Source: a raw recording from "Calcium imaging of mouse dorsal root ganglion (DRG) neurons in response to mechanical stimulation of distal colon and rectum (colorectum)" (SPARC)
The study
The authors remove mouse colorectum with its spinal nerves and dorsal root ganglia (T12 to S1), keep them in 32–34°C Krebs solution, and image ganglion neurons while stimulating the colorectum mechanically, then chemically, to characterise the afferents and map their ganglion locations.

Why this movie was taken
It is one of many recordings across ganglia and stimuli. It shows the L2 ganglion of a male, 26.4 weeks, zymosan group (not explained in the record). VGLUT2 sensory neurons express GCaMP6f, brighter when calcium rises; widefield. The file name suggests graded colorectal distension (15 to 60 mmHg), but this is unsure and onset times are unrecorded. Top panel: fluorescence, reduced in size. Bottom panel: same field, aligned, each spot's rise over baseline relative to its surroundings (black none, white 4%), lightly smoothed; whole-field changes are hidden, and movement, focus shifts or debris can light it up. 175 frames, 0 to 33.9 s, one kept in 16, so brief events may be missed. Scale unknown; the record's frame rate does not fit this file.

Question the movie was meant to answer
Do any neurons in this ganglion change calcium during the colorectal stimulus, and if so where and when?

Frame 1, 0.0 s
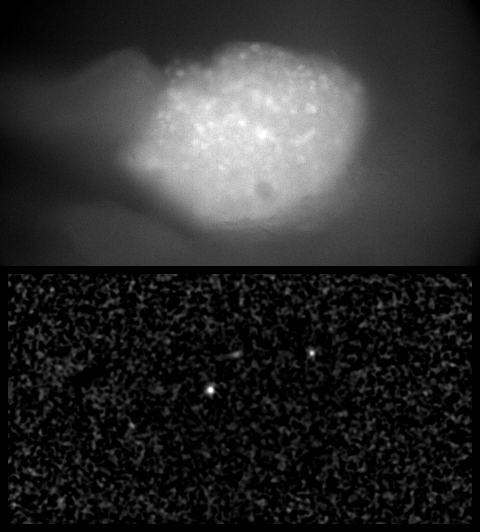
The L2 dorsal root ganglion packs together the cell bodies of pseudounipolar sensory neurons, each sending one axon branch to the periphery and one to the spinal cord. In other work, splanchnic afferents from the mouse colorectum have their somata mainly in T10 to L1 [PMC6288476], so L2 lies at the edge of that supply and only a few of its neurons, if any, should serve the gut. When distension opens mechanosensitive channels in their endings, spikes travel centrally and can invade the soma, where voltage-gated channels admit calcium and GCaMP6f brightens. The experiment asks which somata do this, and whether they respond to the stimulus.

Many somata are visible as rounded, resting-bright profiles, but that brightness largely reflects reporter expression, depth and focus, so it does not identify active cells. Against this mostly quiet population, two compact, soma-sized spots already stand above baseline: a strong one within the central cluster and a weaker one toward the far side of the ganglion. They are probably neurons with raised calcium, from ongoing firing or an earlier input. A fainter streak and a dim spot near the tapered end, probably where the nerve or root joins, are less certain and could be movement or focus change. With stimulus onset unknown, none of these can yet be called colorectal responses.

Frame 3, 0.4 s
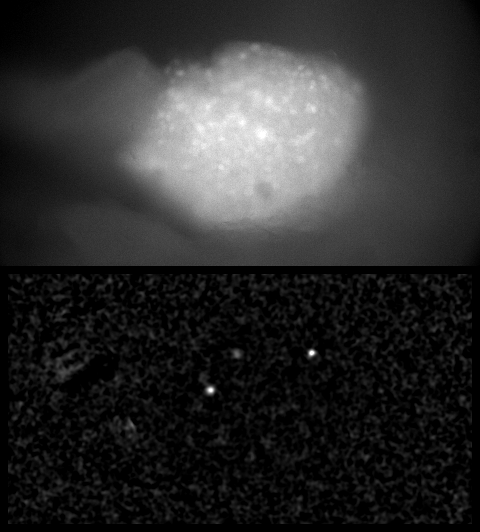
The same small set of neurons stays active, and the one toward the far side of the ganglion has probably gained calcium: its compact spot brightens by 0.2 s and is still bright now, while the neuron in the central cluster stays high. Fresh spikes could produce such a rise, because calcium enters a soma within milliseconds of each spike and GCaMP6f reports it over tens to hundreds of milliseconds, then fades more slowly. The noisier first frame may exaggerate the step.

The faint streak lying between these two neurons has become a rounder, soma-sized spot that persists, so a third, weakly active or deeper cell is now more plausible than movement alone. In contrast, the nerve-side tissue shows paired bright and dark bands and the tapered end a streaky patch, which suggests slight tissue shift rather than firing. No wider group of neurons has joined in, so nothing here marks a stimulus onset.

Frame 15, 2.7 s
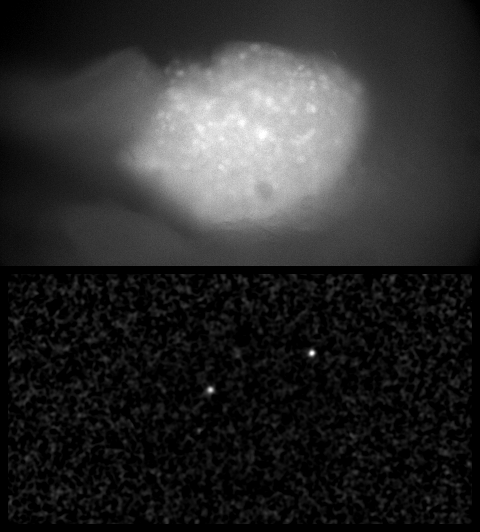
The two leading neurons keep their calcium raised for more than two seconds, the central one wavering in strength (dimmer near 1.2 s, stronger by 1.9 s, weaker again now) and the far-side one remaining clearly above baseline. A single spike's GCaMP6f signal would usually fade largely within this time, so repeated firing probably keeps topping up calcium, although slow clearance after an earlier burst could also sustain it. The central cell's wavering is too small and brief to count as separate bursts.

The weak third spot between them fades gradually almost into background. This fits a soma clearing calcium after its input stopped, through membrane pumps and uptake into ER and mitochondria. However, the nerve-side bands and tapered-end patch also disappear as the tissue settles, so a focus change could explain the fade, and this cell is less certain than I suggested earlier. No new neuron has clearly joined, so recruitment by the colorectal stimulus is still not evident.

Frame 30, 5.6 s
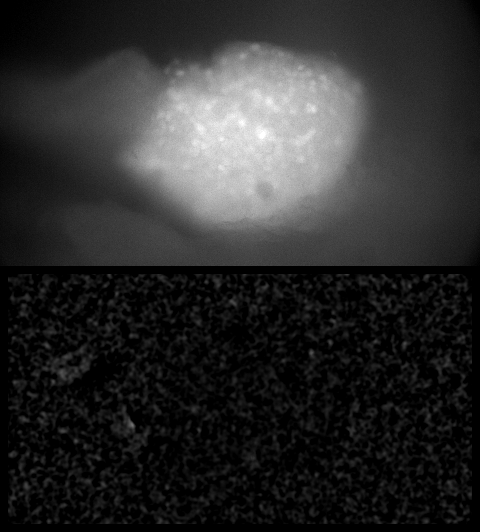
The two active neurons return toward resting calcium, but they do not start together, so their firing probably slowed at different moments. The central soma begins to fall soon after 2 s and has lost about half its signal by 3.7 s. The far-side soma stays near its peak until about 3.2 s, then halves within about a second and still keeps a faint remnant at 5.6 s. With less calcium entering through voltage-gated channels, membrane pumps, exchangers and uptake into ER and mitochondria can bring the soma down, and GCaMP6f follows with some delay. Declines lasting one to three seconds fit clearance after a train of spikes, supporting the idea that firing sustained the earlier plateau.

The overlapping falls could still reflect a shared input ending, such as a stimulus let off, but the lag of about a second between the two cells weakens that reading. Edges of the dark spot, then the nerve side and tapered end, light up as irregular patches, so tissue shift may contribute; yet the resting-bright somata remain recognisable, making gross defocus unlikely. No new neuron convincingly joins.

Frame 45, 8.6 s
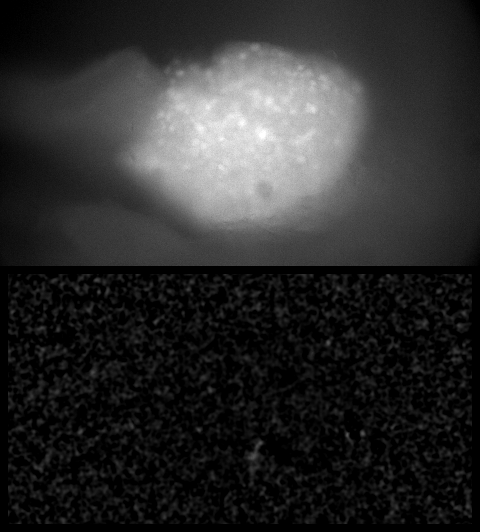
The two neurons that were active earlier have cleared most of their calcium by about 7 s, so neither has kept up sustained firing. The central one may not stay silent: a compact spot returns at exactly its place, peaks near 8.0 s at about a third of its starting strength, and is fading by 8.6 s. A short burst of spikes would do this, but the rise comes while the tissue is moving, so it is not proven. The far-side cell shows no clear recovery, which fits an input that has ended or an adapted afferent.

The strongest signals come from tissue moving rather than neurons firing. The nerve side shows a bright band beside a dark one, and the tapered end a sharp-edged patch; both grow from about 6 s, and the patch persists until about 8.4 s. As they fade, the rim of the dark spot and the ganglion's far margin light up, as a slight shift or tilt would produce. Colorectal movement tugging on the nerves, or bath flow, could cause this.

One tiny, faint spot near the upper far edge persists from 7.0 s beside a resting-bright soma. It brightens and dims with the dark spot's rim, so that cell's displaced edge is the likelier explanation.

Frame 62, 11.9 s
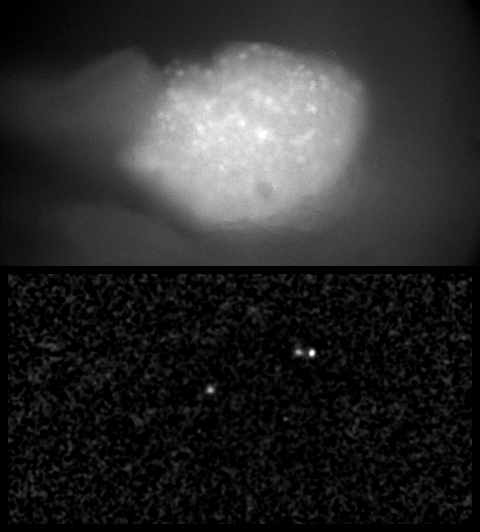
Three neurons raise calcium, probably because their axons have begun carrying spike trains into the ganglion. Two are the cells that were active at the start, since the signals return to the same places. The central soma brightens to a peak near 9.4 s, falls by more than half by 10.5 s, then climbs higher through 11.9 s, which fits a brief burst, partial clearance and renewed firing.

The far-side soma now has an active neighbour on its inner side, and the two rise together from about 9 s. The inner one levels off near 10.5 s, while the outer keeps climbing, so its calcium entry is still outpacing removal. All three signals are compact, without paired dark bands, and the outer cell is also brighter in the fluorescence itself, which argues against tissue shift. The pair's similar early brightness makes scattered light from one cell unlikely; shared input or coupling through satellite glia are guesses.

Onsets within about half a second suggest a common input, perhaps distension, but its timing is unknown. A fourth site, between the pair and the dark spot, begins to rise weakly from about 11.1 s. The faint far-edge spot vanishes and flickers back near 11.5 s, as a displaced edge would.

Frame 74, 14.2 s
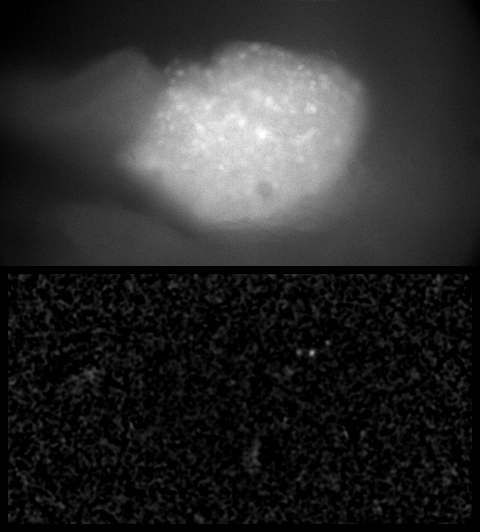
The three recently active neurons are losing calcium, but not together, so their firing has probably slowed or stopped at different times. The central soma fades steadily from about 12 s and is almost gone by 14.2 s, as expected when pumps and ER or mitochondrial uptake outpace entry. Of the upper far-side pair, the inner neuron declines steadily and lingers faintly, while the outer holds its peak until about 13.3 s, then loses half its calcium within about a second.

Near-simultaneous onset with staggered decline would fit afferents sharing an input but adapting at different rates, though separate inputs remain possible.

Meanwhile two weak, compact sites in line between the pair and the dark spot are probably neurons too. The one nearer the dark spot has been raised since the previous interval and holds at a low level. The upper one, just below the pair, appears within half a second at about 12.1–12.6 s, then halves by 14 s, as after a short burst. Both keep their shape while the rim signal comes and goes, although the whole ganglion shifts slightly at 12.6 s, just as the upper one peaks. A tiny spot beside the pair returns at 14.2 s with the rim signal and is probably a displaced edge.

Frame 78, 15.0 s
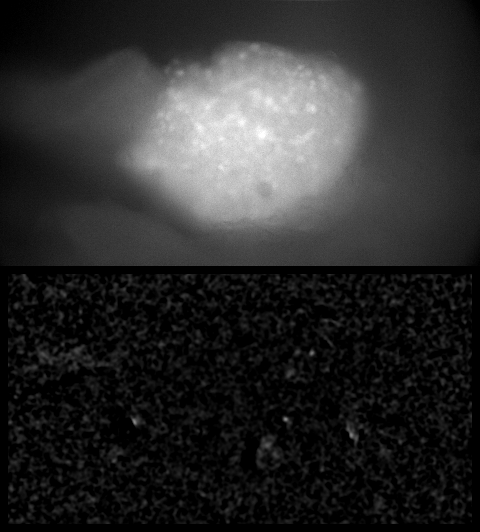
The upper far-side pair keeps clearing calcium, so their firing has probably not resumed. The outer neuron falls from 14.4 s to a faint remnant, and its inner neighbour is barely above background. Calcium removal therefore still outpaces entry in both.

The neuron nearer the dark spot gains calcium instead. Its weak signal, present since about 11 s, dips near 14.4 s and roughly doubles by 14.8 s, then holds to 15.0 s in exactly the same place. Fresh spikes would explain this. The spot is already bright at 14.8 s, when the dark spot's edge artefact is nearly absent, which favours calcium entry over movement. The weaker site just below the pair also persists, so two more cells are probably active at a low level.

Meanwhile the ganglion probably shifts back the other way. The bright side of the dark spot's edge swaps by 15.0 s, while the tapered end and far margin light up beside dark bands. The tiny spot beside the pair disappears over the same period, so it was probably a displaced edge. There is still no broad recruitment.

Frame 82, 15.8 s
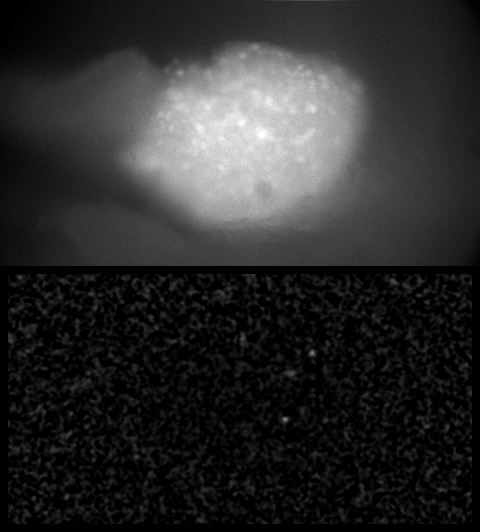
The neuron nearer the dark spot holds its calcium signal after the tissue comes to rest, which strengthens the case that it is genuinely active. The tapered-end patch nearly vanishes by 15.2 s, the dark-spot signal by 15.4 s and the far-margin signal by 15.6 s, yet this compact spot stays in place through 15.8 s. It hardly climbs, so modest firing may be roughly balancing calcium removal, or a short burst may be clearing slowly. The fainter site just below the far-side pair also keeps its place, though it weakens.

The two members of the upper far-side pair now part. The outer one stops declining and gains slightly by 15.8 s, as a few spikes would produce, while its inner neighbour sinks almost into background. If they shared an input earlier, they are no longer following it equally.

A faint, elongated spot toward the upper middle of the ganglion appears at 15.6–15.8 s, too weak to call a neuron. Activity remains confined to a few cells, with no new shared onset that would suggest a fresh colorectal stimulus.

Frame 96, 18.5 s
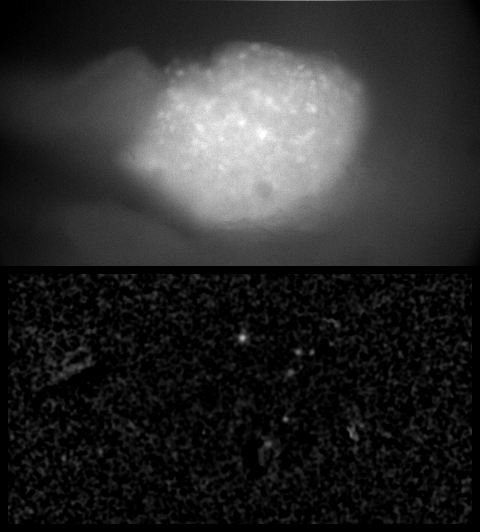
At least one more neuron has probably begun firing. The upper-middle soma, whose faint elongated precursor dimmed by 16.2 s, reappears by 17.1 s and climbs to become the strongest signal by 18.5 s. A rise over more than a second suggests a spike train adding calcium faster than the soma removes it. It is already clear at 17.5 s, when movement signals are weak, and stays compact without a dark partner, which argues against tissue shift.

The neuron nearer the dark spot reaches its peak by about 16.4 s, is high again at 17.5 s, and has lost half of that by 18.5 s, so its firing has probably slowed as the upper-middle cell climbs. In the upper far-side pair, the inner neuron rises again from about 16.8 s to roughly match its outer neighbour, then holds as the outer one weakens. This second gain points to renewed firing in a cell that had almost cleared. The site just below the pair stays weakly raised.

Offset timing suggests separate inputs or differing thresholds rather than one shared onset. Nerve-side bands, the far margin and dark-spot rim indicate renewed movement by 18.5 s.

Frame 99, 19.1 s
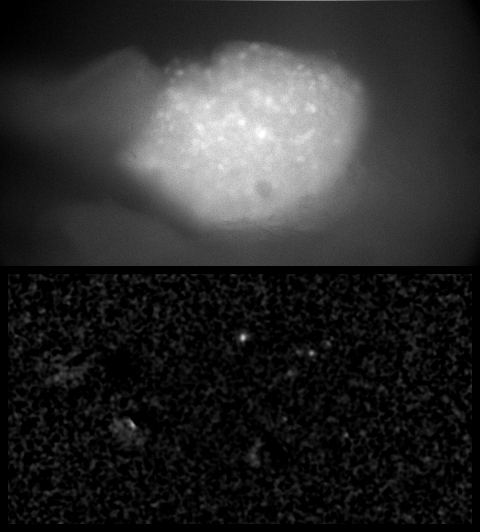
The upper-middle neuron has reached a calcium plateau. Its signal peaks near 18.9 s and is nearly steady from 18.5 to 19.1 s, so ongoing spikes are probably bringing calcium in about as fast as pumps and intracellular stores remove it. It also keeps its place and compact shape while the whole ganglion shifts abruptly, between about 18.7 and 19.3 s: the bright side of the dark spot's rim swaps, the far-margin streak fades and the tapered end lights up. This strengthens the case that it is an active cell.

The outer neuron of the upper far-side pair brightens modestly as its inner partner dims. The change is already visible at 18.9 s, when the dark spot's edge signal is nearly absent, so a real gain in calcium is more likely than displacement. A tiny spot farther out flickers back just as the tissue moves, as it has before, and is probably an edge. The neuron nearer the dark spot has sunk almost to background, consistent with clearance after its firing slowed.

These opposite trends argue against one shared drive to all of them. A sudden displacement of the ganglion could be the colorectum pulling on its nerves, but no neuron rises sharply with it.

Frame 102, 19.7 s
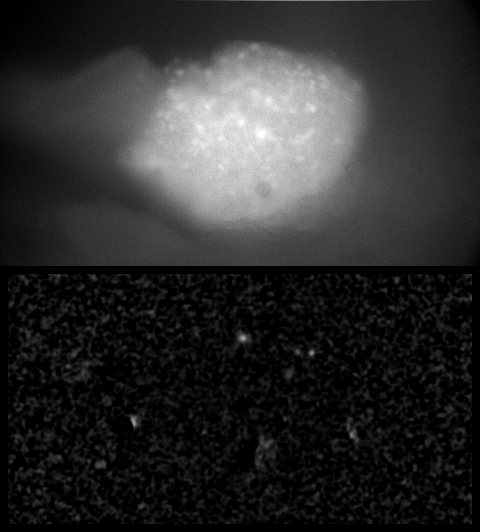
The upper-middle neuron has probably passed its calcium plateau. Its signal weakens modestly from 19.1 to 19.7 s while staying in the same place, as expected if spiking slows and removal begins to outpace entry. The spot also becomes softer and broader, so a small focus change could account for part of the loss.

In the upper far-side group, two neighbouring somata keep their weak calcium signals with little change, and the soma nearer the dark spot stays faint. The outermost spot of the group disappears between 19.3 and 19.7 s. This happens as the tissue reverses again: the nerve-side bands fade, the tapered-end patch shrinks to a sharp edge, and the signal at the dark spot's rim changes sides. Displacement is therefore as plausible as calcium clearance.

The unproven spot toward the far margin vanishes, then gives way to an irregular streak during this shift, so it was probably a tissue edge rather than a neuron. No new neuron convincingly joins.

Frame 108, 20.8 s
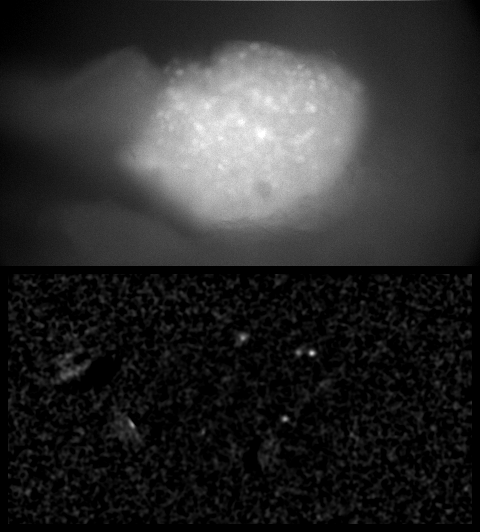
The outer soma of the upper far-side pair has probably resumed firing. It brightens stepwise from 19.7 s, peaks near 20.3 s at about twice its level and stays high to 20.8 s, while its inner neighbour gains less. The rise comes before the nerve-side bands build from 20.5 s and peaks as the tapered-end signal nearly vanishes. This favours fresh calcium entry over tissue shift, although the dark spot's rim is brightest at the same moment.

The upper-middle neuron continues its slow decline in place, consistent with removal outpacing entry. The faint soma below the pair sinks into background by about 20.5 s.

The neuron nearer the dark spot, which had almost cleared, switches on again: its compact spot returns at the same position after 20.5 s and more than doubles by 20.8 s. Although the tissue is moving, a signal that keeps returning to one place is better explained by a soma resuming firing than by a passing edge. Cells still rise and fall separately, without a shared onset that would mark a stimulus.

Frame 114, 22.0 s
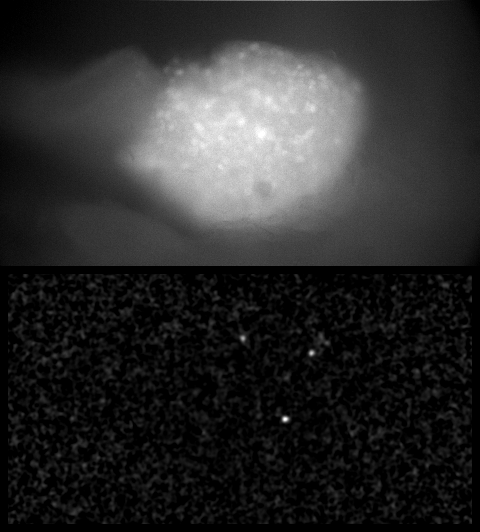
The neuron nearer the dark spot is now firing harder than in its earlier episodes. Its calcium climbs from 20.8 s to about 21.4–21.6 s and stays high to 22.0 s, making it the strongest signal. The tissue settles meanwhile: the nerve-side bands, tapered-end patch and dark-spot rim all fade, yet this compact soma stays lit, so movement cannot be the cause. A rise over about a second, then a hold, suggests repeated spikes bringing calcium in faster than the soma removes it, then roughly matching removal.

The outer soma of the upper far-side pair stays raised but weakens slightly by 22.0 s, while its inner neighbour sinks toward background by about 21.6 s, so their firing has probably diverged. The upper-middle neuron holds a weak signal, so its decline has slowed. A faint, irregular signal returns just beyond the pair from about 21.2 s, where the tiny edge-like spot has flickered before, so it need not be a neuron. Activity remains staggered among a few cells, so no shared stimulus onset is evident.

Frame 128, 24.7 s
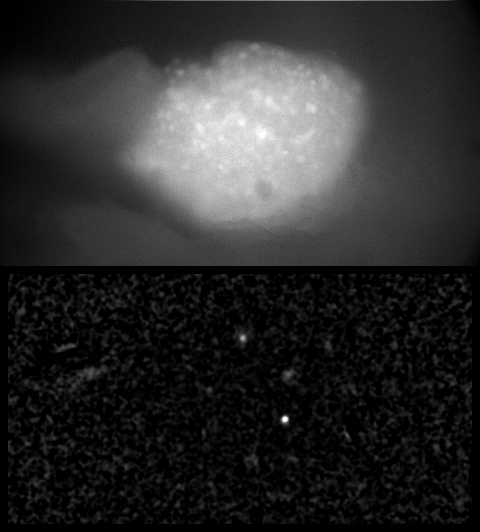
The neuron nearer the dark spot keeps gaining calcium, slowly, through the whole interval. In the fluorescence its rise over its surroundings grows from about 6.5% to about 8%, so firing is probably still adding calcium a little faster than the soma removes it. It has now been strongly raised for over three seconds, longer than a single spike's GCaMP6f signal would usually last.

The outer soma of the upper far-side pair instead clears its calcium, from about 22.2 s. About half remains at 23.2 s and it is nearly lost by 24.0 s, so its firing has probably stopped. The upper-middle neuron dips slightly, then recovers modestly by 24.7 s, perhaps through a few renewed spikes.

The soft spot between that cell and the strongest one strengthens again by 23.4 s and persists. It lies at the weak site seen below the pair before, so a weakly active soma there is likely. The ganglion slides back between about 23.6 and 24.2 s, after being held displaced for nearly five seconds. A faint flicker at the central neuron's place near 24.5 s follows that slide and is probably displacement. A held pull and release would suit a pressure step, yet the strongest cell climbs straight through it.

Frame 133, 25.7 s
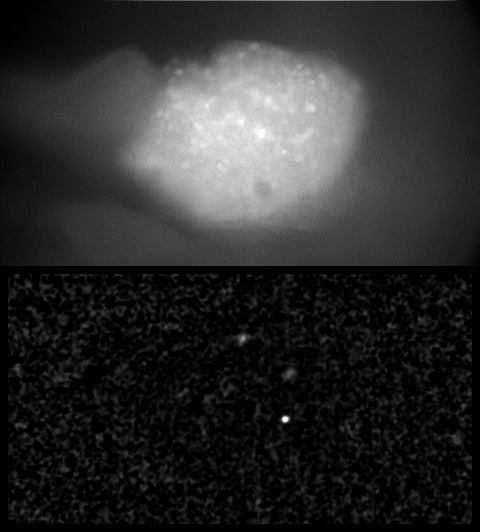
The neuron nearer the dark spot still holds its calcium high, now for more than four seconds, and the fluorescence continues to creep upward, so its firing has probably continued with little sign of slowing.

The tissue does not stay still: local movement signals are weak by 25.1 s, but between about 25.3 and 25.5 s the whole ganglion jumps by roughly a quarter of an active soma's width, the largest displacement so far. Something has probably pulled on its nerves, and a new distension step is a fair guess. Yet no neuron shows a matching rise in the next fraction of a second. The strongest cell passes through the jump without a break.

The soft spot between this cell and the upper-middle neuron keeps its level across the jump, which favours a real, weakly active soma. Its blurred outline would suit a deeper cell. The upper-middle neuron stays weakly raised and dims slightly, so its modest recovery has not built into a new rise.

These three cells stay active at different strengths and none newly joins, so even if the jump marks a stimulus, this ganglion has not responded quickly to it.

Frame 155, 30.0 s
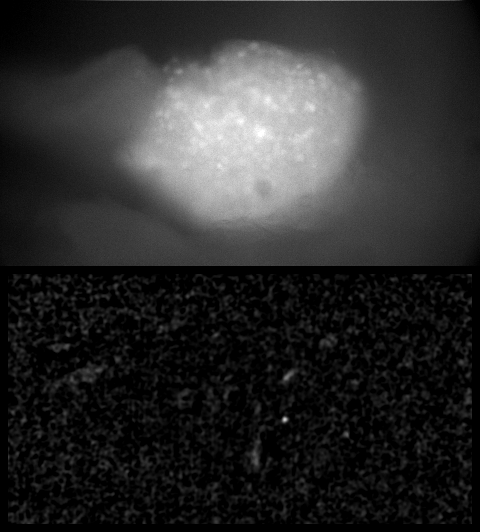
The neuron nearer the dark spot passes its peak and starts losing calcium. The fluorescence climbs to about 10% over its surroundings near 27.5 s, falls from about 27.8 s and is halved by 30.0 s, so its firing has probably slowed or stopped. The upper-middle neuron dims steadily and is close to background by 29 s, consistent with clearance after its last spikes.

At the soft spot between them, the signal dims briefly near 26.5 s, then climbs to a peak around 28.8–29.2 s before weakening. The centre of the signal has moved by about half a soma from where the weak spot lay, while the neighbouring bright cell has not moved relative to it. This suggests two overlapping neurons, with the second now carrying most of the calcium. The sharper outline fits that better than a change of depth.

The ganglion meanwhile stays in its displaced position from 25.5 s to the end of the interval. If a distension step holds it there, the strongest neuron declines during the step and the other rises only after about two seconds, so neither simply follows it. These opposing trends still show no shared stimulus onset.

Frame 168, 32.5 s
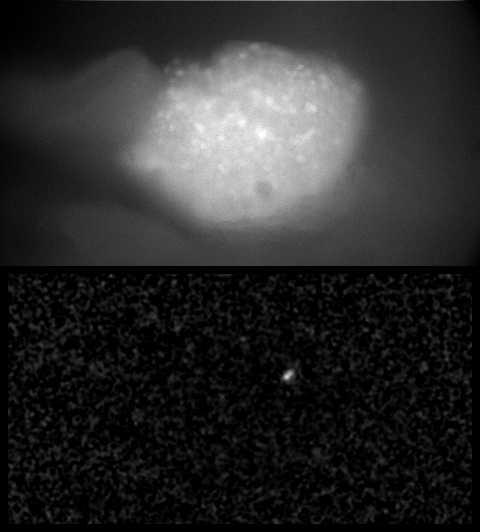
The close pair of somata at the former soft spot holds the strongest calcium signal, so at least one of them has probably kept firing or resumed. Its weakening at 30.0 s was brief: it brightens by 30.4 s, becomes strong by about 30.8 s and stays raised to 32.5 s. Calcium entry probably first outpaced removal, then roughly balanced it. The ganglion snaps back from its displaced position between about 30.2 and 30.4 s, so part of that dip and rebound may be displacement; the two steady seconds afterwards are not. The oblique shape still fits two overlapping cells.

The neuron nearer the dark spot nearly finishes clearing its calcium, faint by 31.2 s and close to background by 32 s, so sustained firing there has probably ended. A weak, compact signal returns at the central neuron's place, peaks near 30.7 s and is gone by 32.5 s. It may be a few spikes, but it follows the snap, as its earlier flicker followed a slide, so displacement is as likely.

If the snap marks a pressure release, the site that is still active has outlasted it. One site rising as another falls continues the staggered pattern, and no wider recruitment marks a shared colorectal stimulus.

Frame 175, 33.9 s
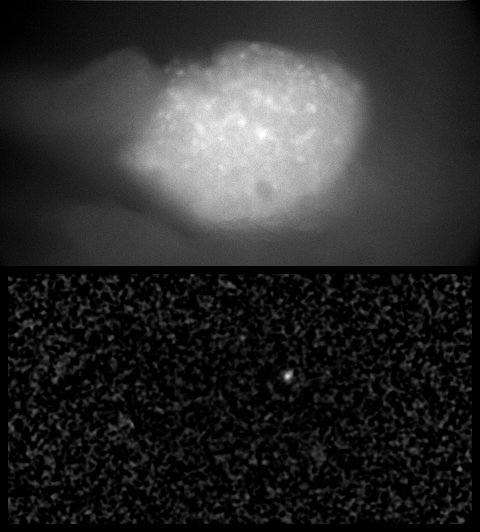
The close pair of somata at the former soft spot probably keeps firing to the end of the recording, because its calcium stays raised for more than three seconds after its climb at 30.4–30.8 s and gains a little more after 32.7 s. It looks slightly smaller at 33.9 s, but that frame is noisier, so a decline is not established.

A second, weaker signal builds at the upper-middle neuron's position from 32.7 s, is clearest at 33.5–33.7 s and is weaker in the noisy last frame. That cell may have fired a few more spikes. However, the dark spot's rim and, at the end, the tapered end also light faintly, so slight movement could contribute.

Across the recording, a handful of neurons probably raise calcium, mostly at staggered times and for several seconds each. The near-simultaneous rise of three cells around 9–10 s suggests a shared input. The ganglion's own displacements, held for about five seconds and ending near 17, 24 and 30 s, probably mark distension steps, and no neuron follows them. That favours ongoing firing, or input arriving along other nerves, over responses tied to each step.

